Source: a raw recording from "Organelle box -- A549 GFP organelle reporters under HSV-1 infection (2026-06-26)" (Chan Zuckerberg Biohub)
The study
Live human A549 lung adenocarcinoma cells, each well carrying one GFP-tagged organelle marker, were left uninfected or given mCherry-tagged herpes simplex virus 1 (HSV-1) at MOI 3 and imaged on a spinning-disk confocal every 3 h. The collection pairs organelle reporters with label-free phase, DNA and virus signals.

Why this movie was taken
It is one uninfected control field (well A6), one of 9 control fields for this marker, for comparison with 32 infected fields (wells B6, C6). Top left: GFP-tagged CLTA, a marker for clathrin-coated vesicles, as a maximum projection that may not span the full cell depth. Top right: phase reconstructed from brightfield, one plane. Bottom left: the virus's mCherry channel, which reports infected cells, one plane. Bottom right: Hoechst (DNA), one plane. There are only 7 frames, at 0, 3, 6, 9, 12, 15 and 18 h after virus was added to the infected wells; no virus was added here. Scale 0.352 µm per pixel. Fluorescence has fixed contrast and gamma 0.7, and the brightest parts can saturate. Bleaching, drift and focus are uncorrected. Cells can move, divide or detach unseen between frames. The field was not chosen for what it shows and may be uneventful.

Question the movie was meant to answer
Without infection, do the distribution and brightness of the clathrin marker, and the cells' number, shape and nuclei, change over 18 h, and if so how?

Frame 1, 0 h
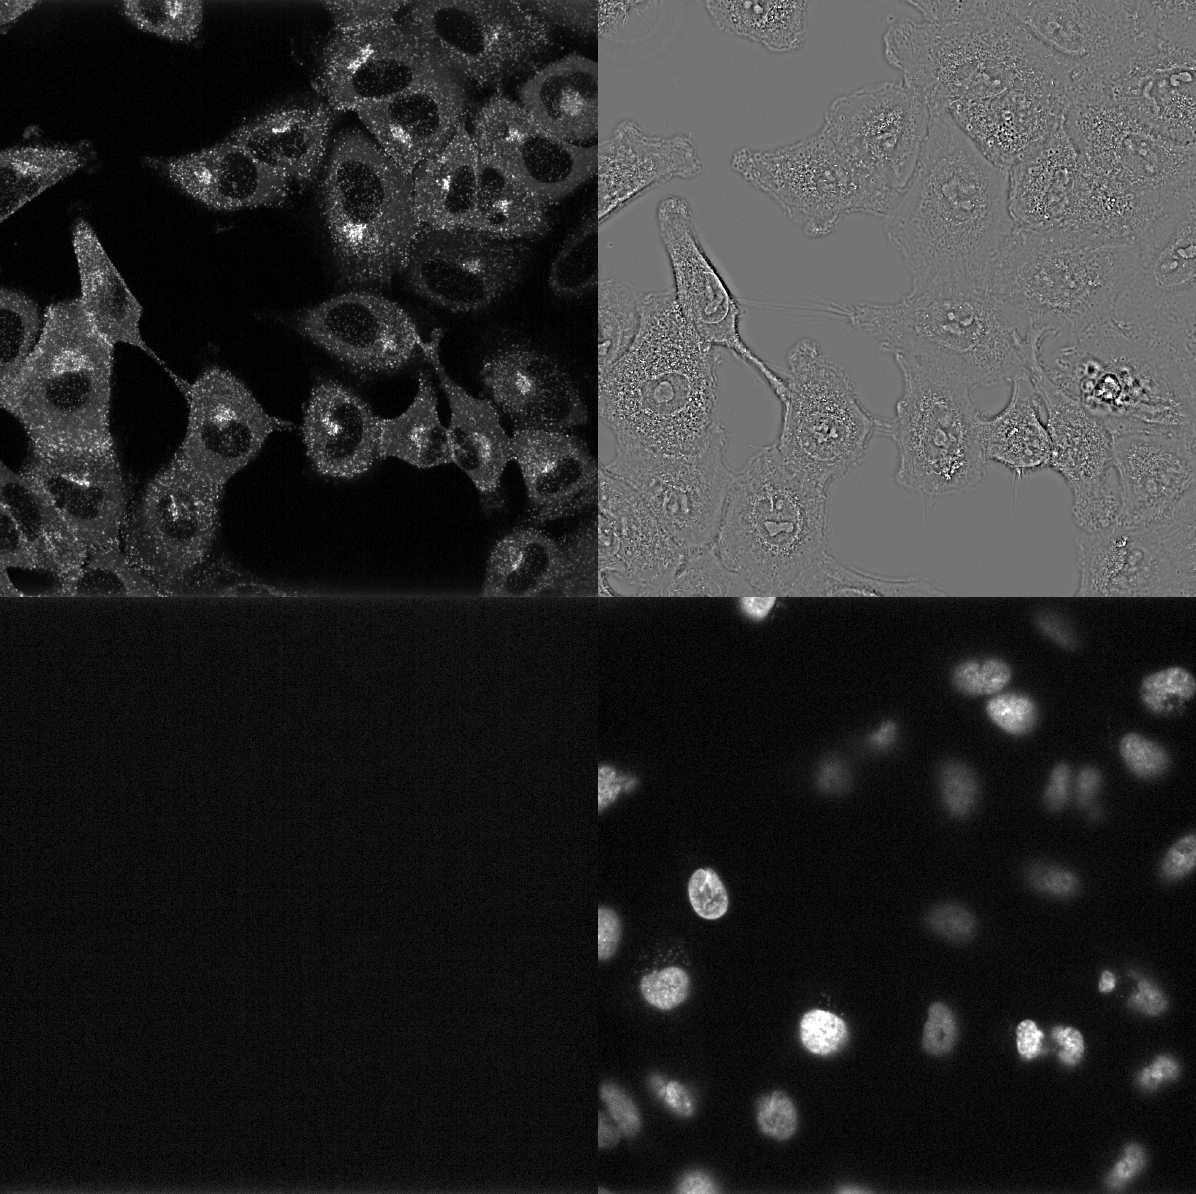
These A549 lung epithelial cells are running their normal membrane traffic, and this uninfected field sets the baseline for judging what HSV-1 does to it. Clathrin light chain A joins clathrin heavy chain in the lattice that shapes coated pits at the plasma membrane, which internalise receptors, and coats carriers at the trans-Golgi network and endosomes; coats then disassemble into a cytosolic pool. All three pools seem present: CLTA forms a bright cluster beside most nuclei, probably trans-Golgi and recycling endosomes, with scattered puncta out to the cell edges and a diffuse haze that is largely excluded from nuclei. The projection cannot separate surface pits from internal vesicles.

The cells are spread and subconfluent, in contacting islands with open space to move or divide into. One spindle-shaped cell reaches a neighbour through a thin process. Nuclei look mostly interphase, with textured chromatin and no obvious metaphase plate; two small, bright, adjacent nuclei in neighbouring small cells may be recent daughters. Their differing brightness partly reflects a single focal plane. One vacuolated, highly refractile region lies near a small compact DNA body, perhaps a dying cell or engulfed debris. The mCherry channel shows no signal above background, as expected without virus.

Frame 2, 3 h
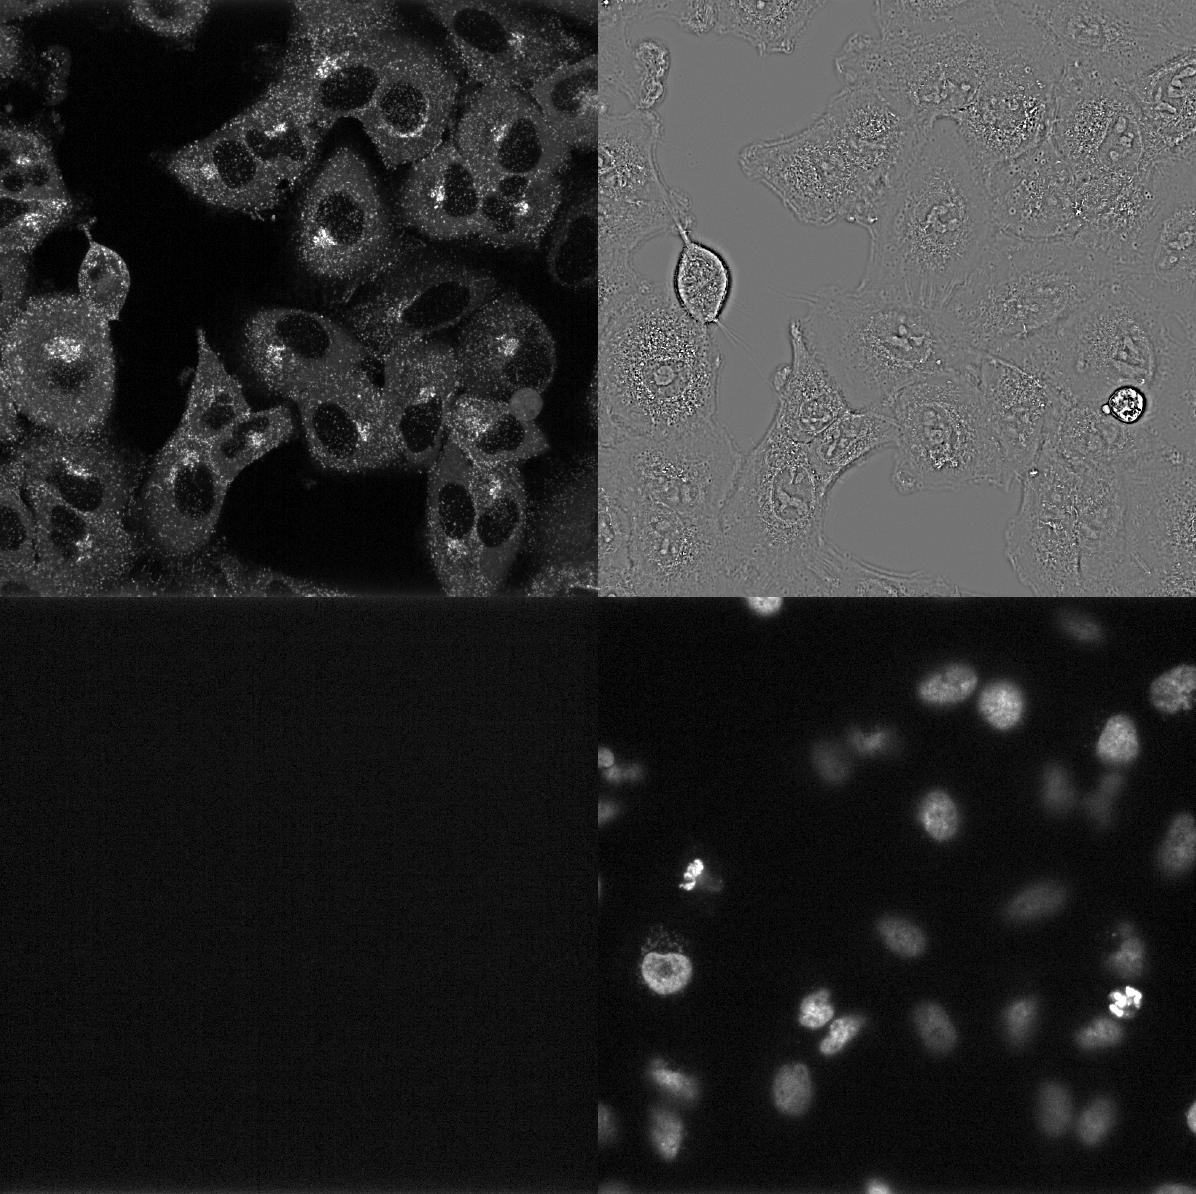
The uninfected population is turning over, with a probable completed division, a second cell in mitosis and a cell death within 3 h. Near the field's centre-left, the cell with one large, bright, round nucleus has been replaced by two smaller touching cells with paired nuclei, which are probably its daughters. Each has CLTA puncta and a cluster by its nucleus; in other cells, Golgi stacks break up in mitosis and reassemble afterwards.

The suspected dying cell is now a refractile sphere with bright DNA fragments and nearly uniform CLTA, consistent with apoptosis and loss of organised coats. It may be the earlier vacuolated body, but the gap prevents certain tracking. The spindle-shaped cell has drawn in its body, keeping a trailing process and fine retraction fibres, around condensed DNA with chromosome-like arms. Mitosis is likelier than apoptosis: it has no nuclear void or compact CLTA cluster, still carries many CLTA puncta, and shows a smooth CLTA haze beside the chromosomes where a spindle would lie. A fainter second DNA patch about 9 µm away may be a sister set out of the plane, so it could already be in anaphase.

Other cells have crawled and reshaped while keeping juxtanuclear CLTA, so baseline traffic persists. With mCherry still absent, rounding and condensed DNA alone cannot indicate infection.

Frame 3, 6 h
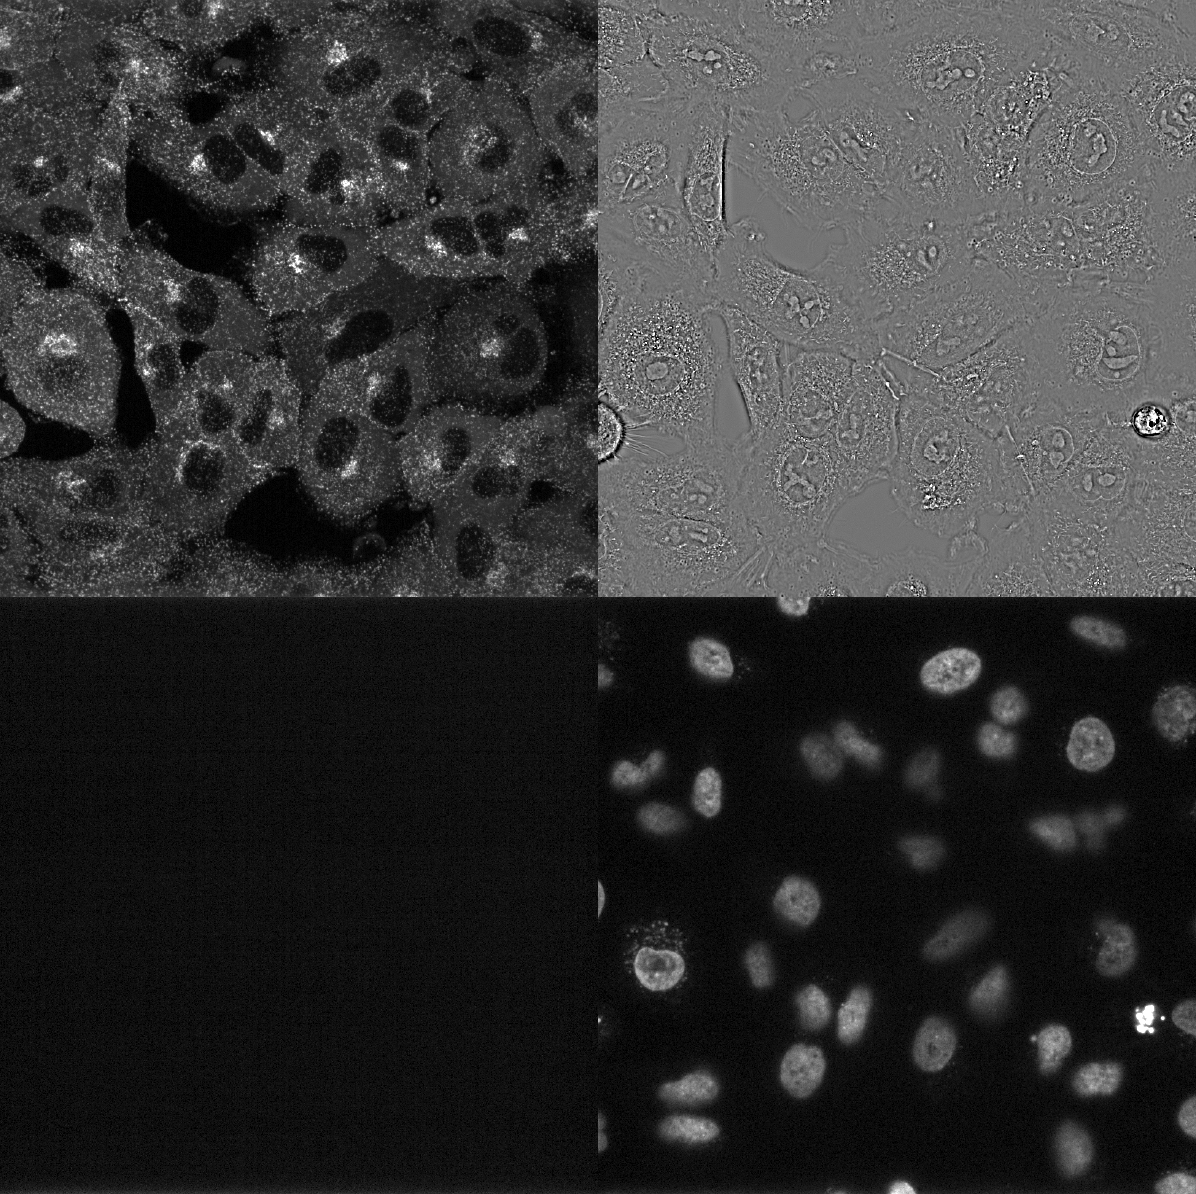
The cells are spreading and crawling into the free surface, so a loose set of islands is becoming a nearly continuous sheet. Bare surface has fallen from about a quarter of the field to roughly 5%, and flattened cells now occupy the formerly bare upper left. Visible nuclei rise from about 34 to about 40, partly by division. Near the top, one large bright nucleus has been replaced by a touching pair of about 135 µm² each, with their own CLTA clusters, probably daughters. The centre-left daughters have spread and their nuclei have moved apart, which supports their recent division.

The rounded spindle cell is gone, and two narrow spindle-shaped cells with small nuclei lie on either side of its place, probably its respread daughters; the 3 h gap leaves the match uncertain. A rounded cell with retraction fibres at the left edge cannot be matched to it.

CLTA stays clustered beside most nuclei, while peripheral puncta look more numerous across the wider cells. Probably flattening brings more surface-coated pits into the projection; more endocytosis is not shown.

The apoptotic sphere retains condensed DNA and a smooth disc of CLTA, about twice its surroundings, so it still holds marker protein without organised coats. mCherry remains absent.

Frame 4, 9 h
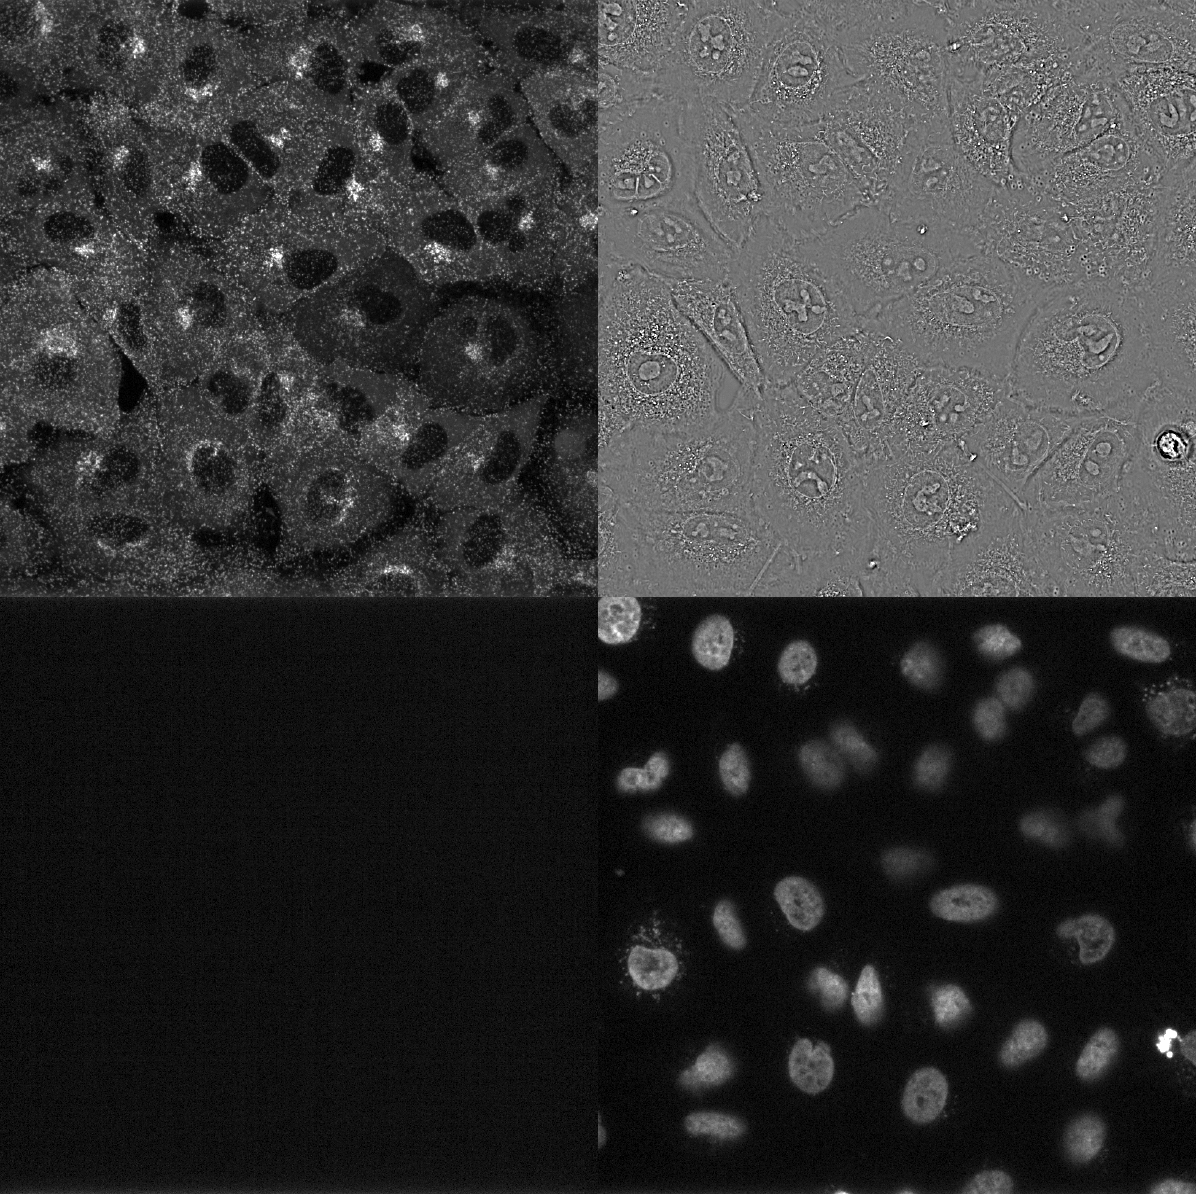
The cells have closed almost all remaining free surface and now form a nearly continuous sheet, leaving only slits between neighbours. Spreading and crawling probably did most of this, since nuclear number rose only slightly. In the upper right, one large round nucleus has been replaced by two smaller nuclei separated by a cell border, so that cell probably divided; each cell has its own juxtanuclear CLTA patch.

CLTA traffic keeps its baseline layout of clusters, peripheral puncta and haze. In the right-hand cell with lower haze, the nucleus has become more deeply indented and the CLTA cluster sits in the hollow, probably because the centrosome–Golgi region presses on the nuclear envelope. Deformed nuclei therefore occur without virus.

The apoptotic remnant has shifted along with an adjacent nucleus, so a neighbour may be carrying or engulfing it. The rounded left-edge cell is no longer visible; it may have respread or left. mCherry remains absent.

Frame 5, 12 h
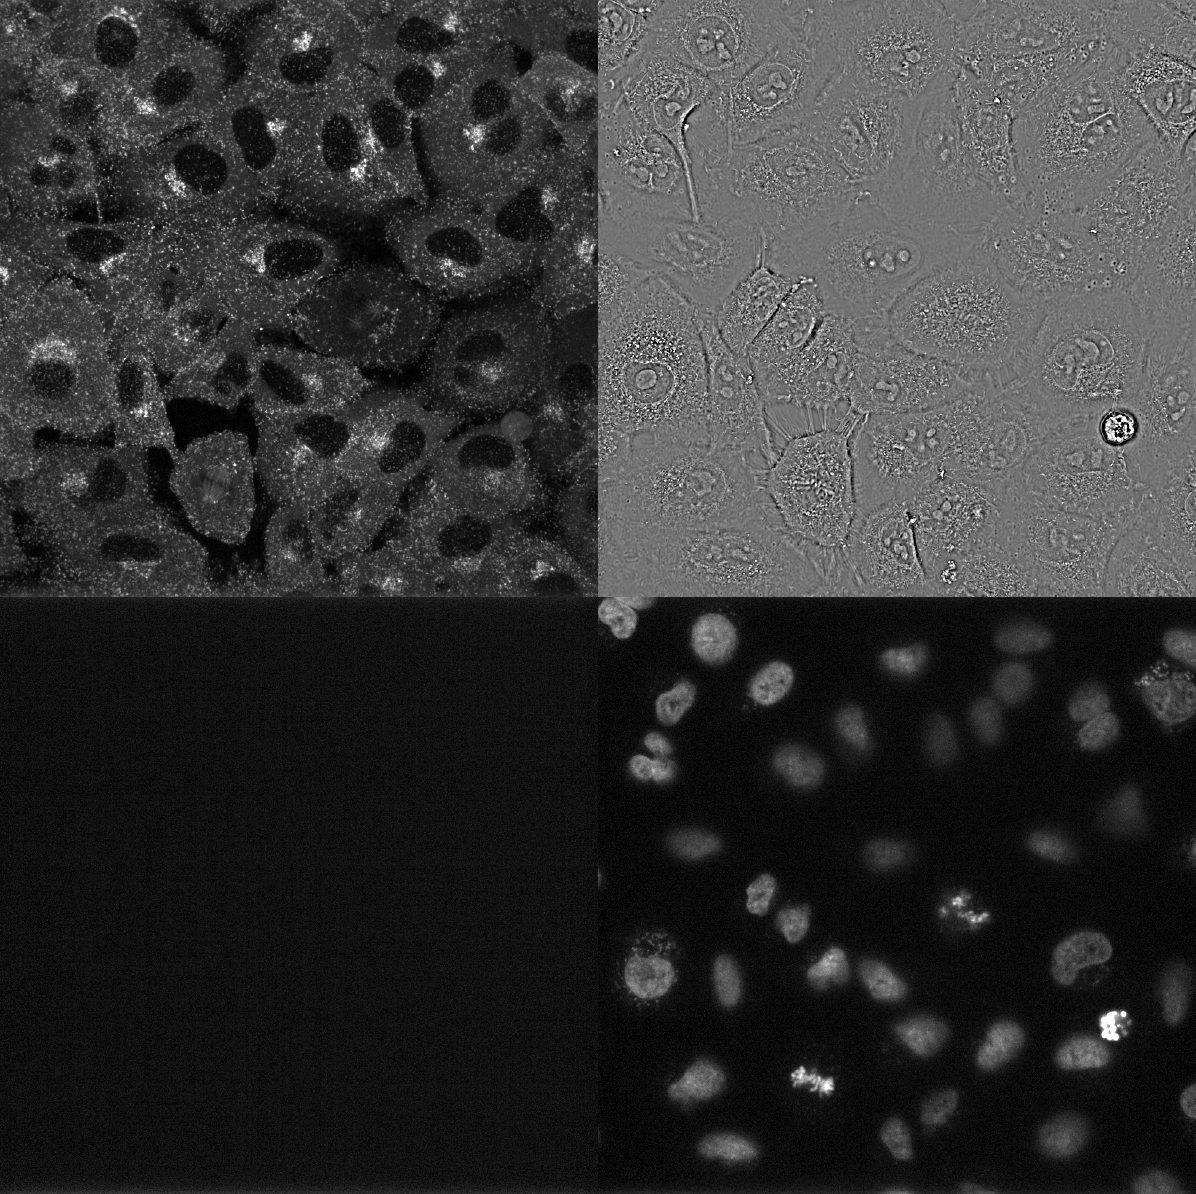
Cell division now dominates this sheet, so it is still proliferating although nearly closed. Two cells are in mitosis. The lower one has pulled in around an irregular chromosome plate about 12 µm long, probably late prometaphase or early metaphase, and stays tethered by retraction fibres; its contraction reopens gaps. The central low-haze cell has scattered chromosome clumps, suggesting prometaphase, yet remains broad and flat. Two other large nuclei, one left of centre and one near the bottom, have each been replaced by smaller pairs in separate cells, probably daughters.

Both mitotic cells have lost the nuclear void and compact juxtanuclear CLTA cluster, consistent with nuclear-envelope breakdown and Golgi dispersal. Part of their clathrin now marks the spindle: in the lower cell CLTA fibres run to the plate from both sides, and in the central cell two small CLTA asters lie about 9 µm apart among the chromosomes. In other cells clathrin bridges and stabilises kinetochore fibres (PMC3702553). Interphase neighbours keep their clusters, so CLTA dispersal can occur without virus.

The upper-right daughter nuclei now abut along a sharp line beside one CLTA patch where there were two, so that cell may have become binucleate.

The apoptotic sphere, still with dim smooth CLTA, now lies beside a different nucleus, weakening my idea that one neighbour was carrying it. mCherry remains absent.

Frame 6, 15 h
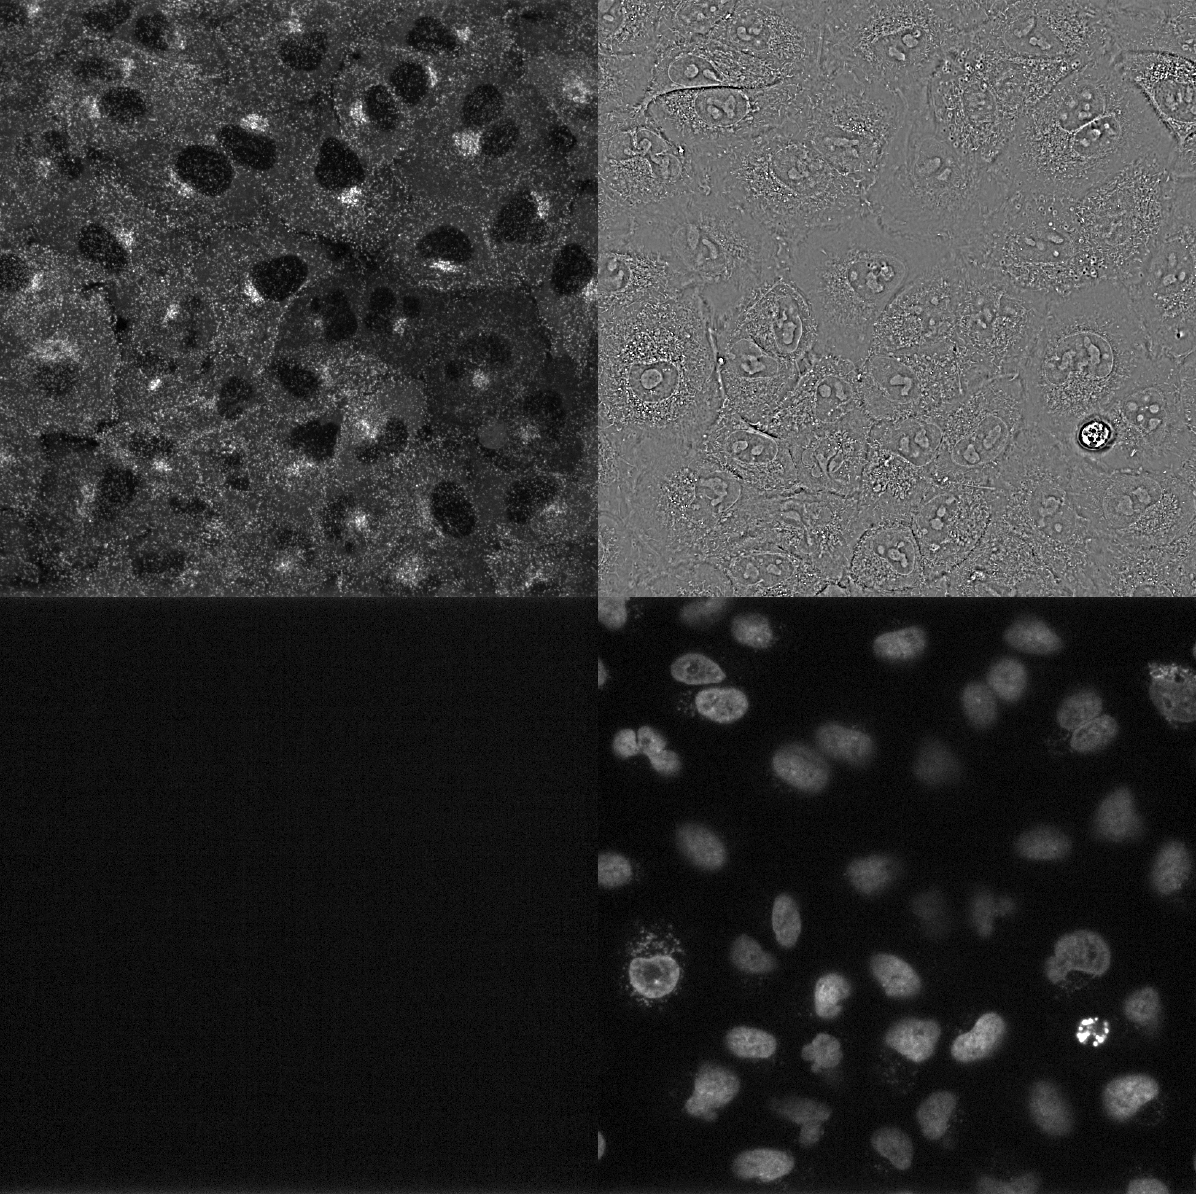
Both mitotic cells have probably finished dividing and rejoined the sheet. The central low-haze cell's scattered chromosomes are gone, replaced by two dim nuclei in adjacent cells that share its low CLTA haze. The lower contracted cell has lost its retraction fibres, and two small nuclei lie near its former place while respread cells fill the surrounding gaps. CLTA again leaves nuclear voids, and both central daughters have a small juxtanuclear focus, consistent with nuclear envelopes reforming and the Golgi gathering again.

Several of these nuclei are lobed. Probably some chromosomes lagged and were enclosed separately, which would fit the poor alignment at 12 h; anaphase went unseen, and Hoechst phototoxicity could contribute.

Other interphase cells keep CLTA clusters and puncta. The large left-hand cell's chromatin looks rim-enriched, as it did at 3 to 9 h but not at 12 h; its nuclear size and CLTA cluster hardly change, so this probably reflects where the focal plane cuts the nucleus, and it arises without virus. The indented right-hand nucleus still holds CLTA in its hollow, and the apoptotic body's DNA has separated into discrete fragments. mCherry remains absent.

